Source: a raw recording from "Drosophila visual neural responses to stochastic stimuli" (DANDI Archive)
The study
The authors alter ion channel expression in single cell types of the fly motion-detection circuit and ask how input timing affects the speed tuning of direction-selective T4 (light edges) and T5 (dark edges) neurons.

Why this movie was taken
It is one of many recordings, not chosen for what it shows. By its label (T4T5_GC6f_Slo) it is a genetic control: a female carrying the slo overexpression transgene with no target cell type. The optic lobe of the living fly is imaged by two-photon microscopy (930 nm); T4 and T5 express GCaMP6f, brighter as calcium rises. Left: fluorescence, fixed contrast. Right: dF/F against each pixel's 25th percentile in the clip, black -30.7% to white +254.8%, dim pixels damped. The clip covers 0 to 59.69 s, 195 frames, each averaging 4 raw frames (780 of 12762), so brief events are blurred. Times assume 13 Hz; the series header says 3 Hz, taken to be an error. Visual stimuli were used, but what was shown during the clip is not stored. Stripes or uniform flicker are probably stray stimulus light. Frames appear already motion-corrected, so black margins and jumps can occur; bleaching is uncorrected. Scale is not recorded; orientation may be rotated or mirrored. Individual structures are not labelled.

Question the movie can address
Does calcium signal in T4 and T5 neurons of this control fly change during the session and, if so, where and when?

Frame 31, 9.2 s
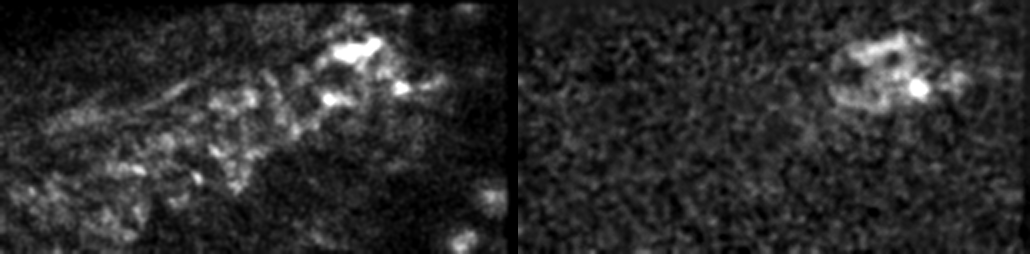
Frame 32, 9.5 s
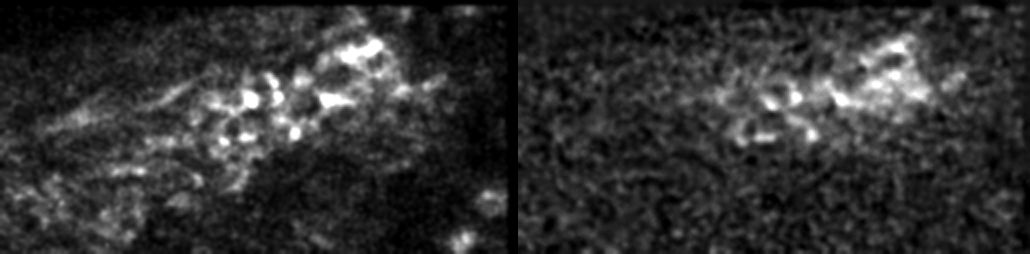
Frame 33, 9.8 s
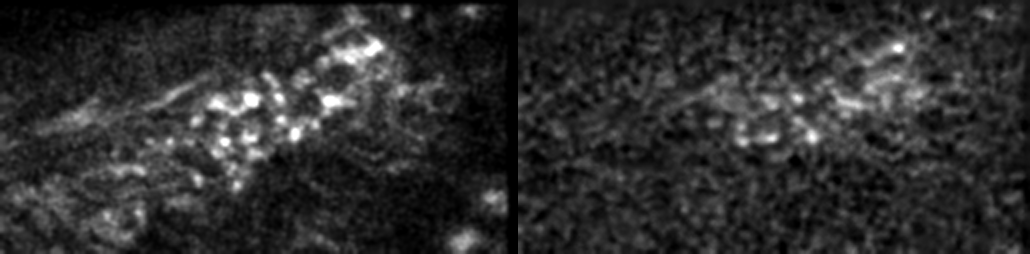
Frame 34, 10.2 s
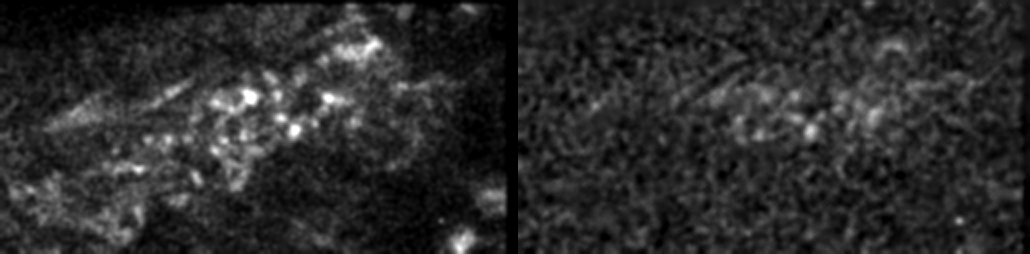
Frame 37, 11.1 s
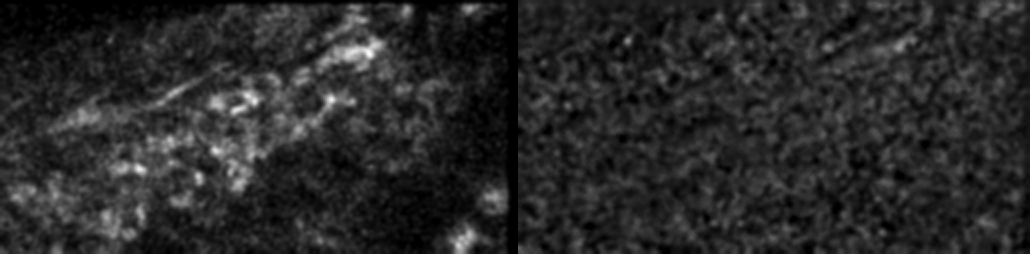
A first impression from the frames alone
The same end of the arbor leads three bouts at 8.9, 34.5 and 57.8 s. Frames: all three large bouts at this end start in the lobed cluster, with onsets about 26 and 23 s apart and near-rest calcium through most of the time between. Per the notes, the outer site joins within about 0.6 s each time, and other flies of the dataset are active in similar windows. Established: T4/T5 respond to motion and project retinotopically. Inference: a shared stimulus schedule that repeatedly enters the same part of the visual field explains this better than spontaneous firing. If so, the missing stimulus record could be partly recovered from the neural data. Three bouts in one fly are few, and the interval is not constant.

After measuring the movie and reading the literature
Bouts follow a shared 24-second stimulus brightness cycle
In one fly, three bursts of calcium at one end of the motion-detector band each begin while stray light, probably from the stimulus, is rising on a roughly 24-second cycle seen in most other flies checked, so they are most simply ordinary responses to a repeated visual stimulus.

The decisive test, alignment with stimulus logs, cannot be run because the logs are not stored. The timing test in this fly alone is weak (p 0.03-0.09). The argument rests on agreement between six flies.

T4 neurons signal moving light edges and T5 dark edges (established; PMC5582866). In this control fly the lobed cluster brightens three times, from about 8.9, 34.5 and 57.8 s, with peaks of 80-99% against noise of 8%. The bouts are local, motion is small and saturation negligible, so they are real. The cluster precedes the outer site in 2 of 3 bouts, by one averaged frame; four-frame averaging could have produced that order. Along the whole band this end leads in 1 of 2 episodes: the opposite end fires first in episode 1 (8.0 s) and last in episode 2 (about 39.5 s).

The movie carries a clock of its own. Dark pixels show a slow pedestal rising around 8-14, 32-37 and 56-59 s and falling around 21-26 and 44-50 s. In this movie it adds 21-25 raw units in all six brightness classes, as added light would; a proportional calcium change would not. In three other movies the step shrinks in brighter pixels, so uniformity is not shown for every fly. The cycle agrees strongly with the other flies in 4 of 6 movies, moderately in one and weakly in one. Stray stimulus light is a recognised artefact (PMC7515906); that it is the source here is inferred.

All 3 cluster onsets fall in rises measured in other flies. In falls the cluster stays near rest, while three other flies respond to at least one fall. Across six flies 22 of 26 bouts begin in a transition, though transitions fill about half the clip; 17 begin in rises, which fill about a quarter. Activity is synchronised (mean r 0.34, p=0.0002), but 9 of 15 single pairs are not significant and the strict common-shift test gives p=0.04.

I conclude that a shared scripted stimulus drives the bouts (90%) and that this field responds mainly to light increments (75%). That the cells are T4, and that the stimulus is a moving light edge (60%), is untested. The nearest paper opened, PMC13211874, began every T4/T5 recording with light and dark edges moving in four directions. The first reader was right about a schedule; identical re-entry at one visual location is not shown.

The source paper could not be opened. The biology is ordinary. What remains is practical: stray light may date the stimulus in files lacking logs.

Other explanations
1) Spontaneous or state-driven bursts. For: the main fly alone is weak (p 0.03-0.09), and 4 of 26 bouts miss transitions. Against: synchrony across six flies, p=0.0002. About 7%.
2) The bouts are themselves stray light or image motion. Against: local, up to 194% dF/F, while the pedestal is about 23 raw units on a cluster baseline of 459; shifts under 2 px. About 1%.
3) The first reader's version: the stimulus re-enters the same part of the field each time. For: bouts 1 and 2 share pixels (r 0.66); 1-3 and 2-3 less (0.35, 0.41). Against: the opposite end fires before the cluster in episode 1 and after it in episode 2. Light edges moving in different directions fit at least as well. About 30%, within the stimulus explanation.
4) The pedestal is brain-wide calcium or neuropil. For: in other2, other3 and other5 the apparent step shrinks in brighter pixels (other5 to -1.7), possibly bleaching, and other4 has a larger step (51). Against: in the main movie it persists at 13-22 s with almost no active pixels and does not scale with baseline. About 5%.

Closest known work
PMC13211874 (opened), the nearest: T4/T5 recordings always started with ON and OFF edges moving in four directions at 20 deg/s, used to select regions of interest. Same: cells, method, a stereotyped opening stimulus. Differs: another study and other flies; no reconstruction from stray light; timing not compared.
PMC5582866 (opened): T4 respond to brightness increments, T5 to decrements, in a retinotopic optic lobe. Same: ON/OFF split. Differs: does not address timing from stray light.
PMC7515906 (opened): stimulus light inside the detection range leaves an artefact in two-photon images. Same: the likely source of the pedestal. Differs: filters it out rather than using it.
Left as new: only the use of the pedestal as a stimulus clock in this dataset.

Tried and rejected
Cluster-first as a fixed lead: 2 of 3 bouts, one frame only. This end leading the band: contradicted in 1 of 2 episodes. Bouts as motion or light artefact: rejected. One-fly onset test: all three onsets in rises at every threshold tried, but p 0.031-0.077. Pixel patterns of rises against falls in other flies are mixed (other4 rise1-fall1 r 0.59; other2 rise2-fall2 0.47), so ON and OFF cells were not separated there. Single-fly tests against rises failed (p>0.05) in 2 of 6 flies, other2 (0.16) and other5 (0.09); other2 passed for any transition. 9 of 15 activity pairs were not significant. The rise/fall windows of a check and the event threshold of a check were chosen after seeing traces.
Processing: averaging four raw frames (0.31 s) could hide or create a one-frame order, so the short lead is not relied on. It cannot create a shared 24 s cycle. The clip is the first 6% of the recording and cuts bout 3. A single optical plane could miss earlier activity elsewhere. Bleaching is uncorrected and may reduce later steps.

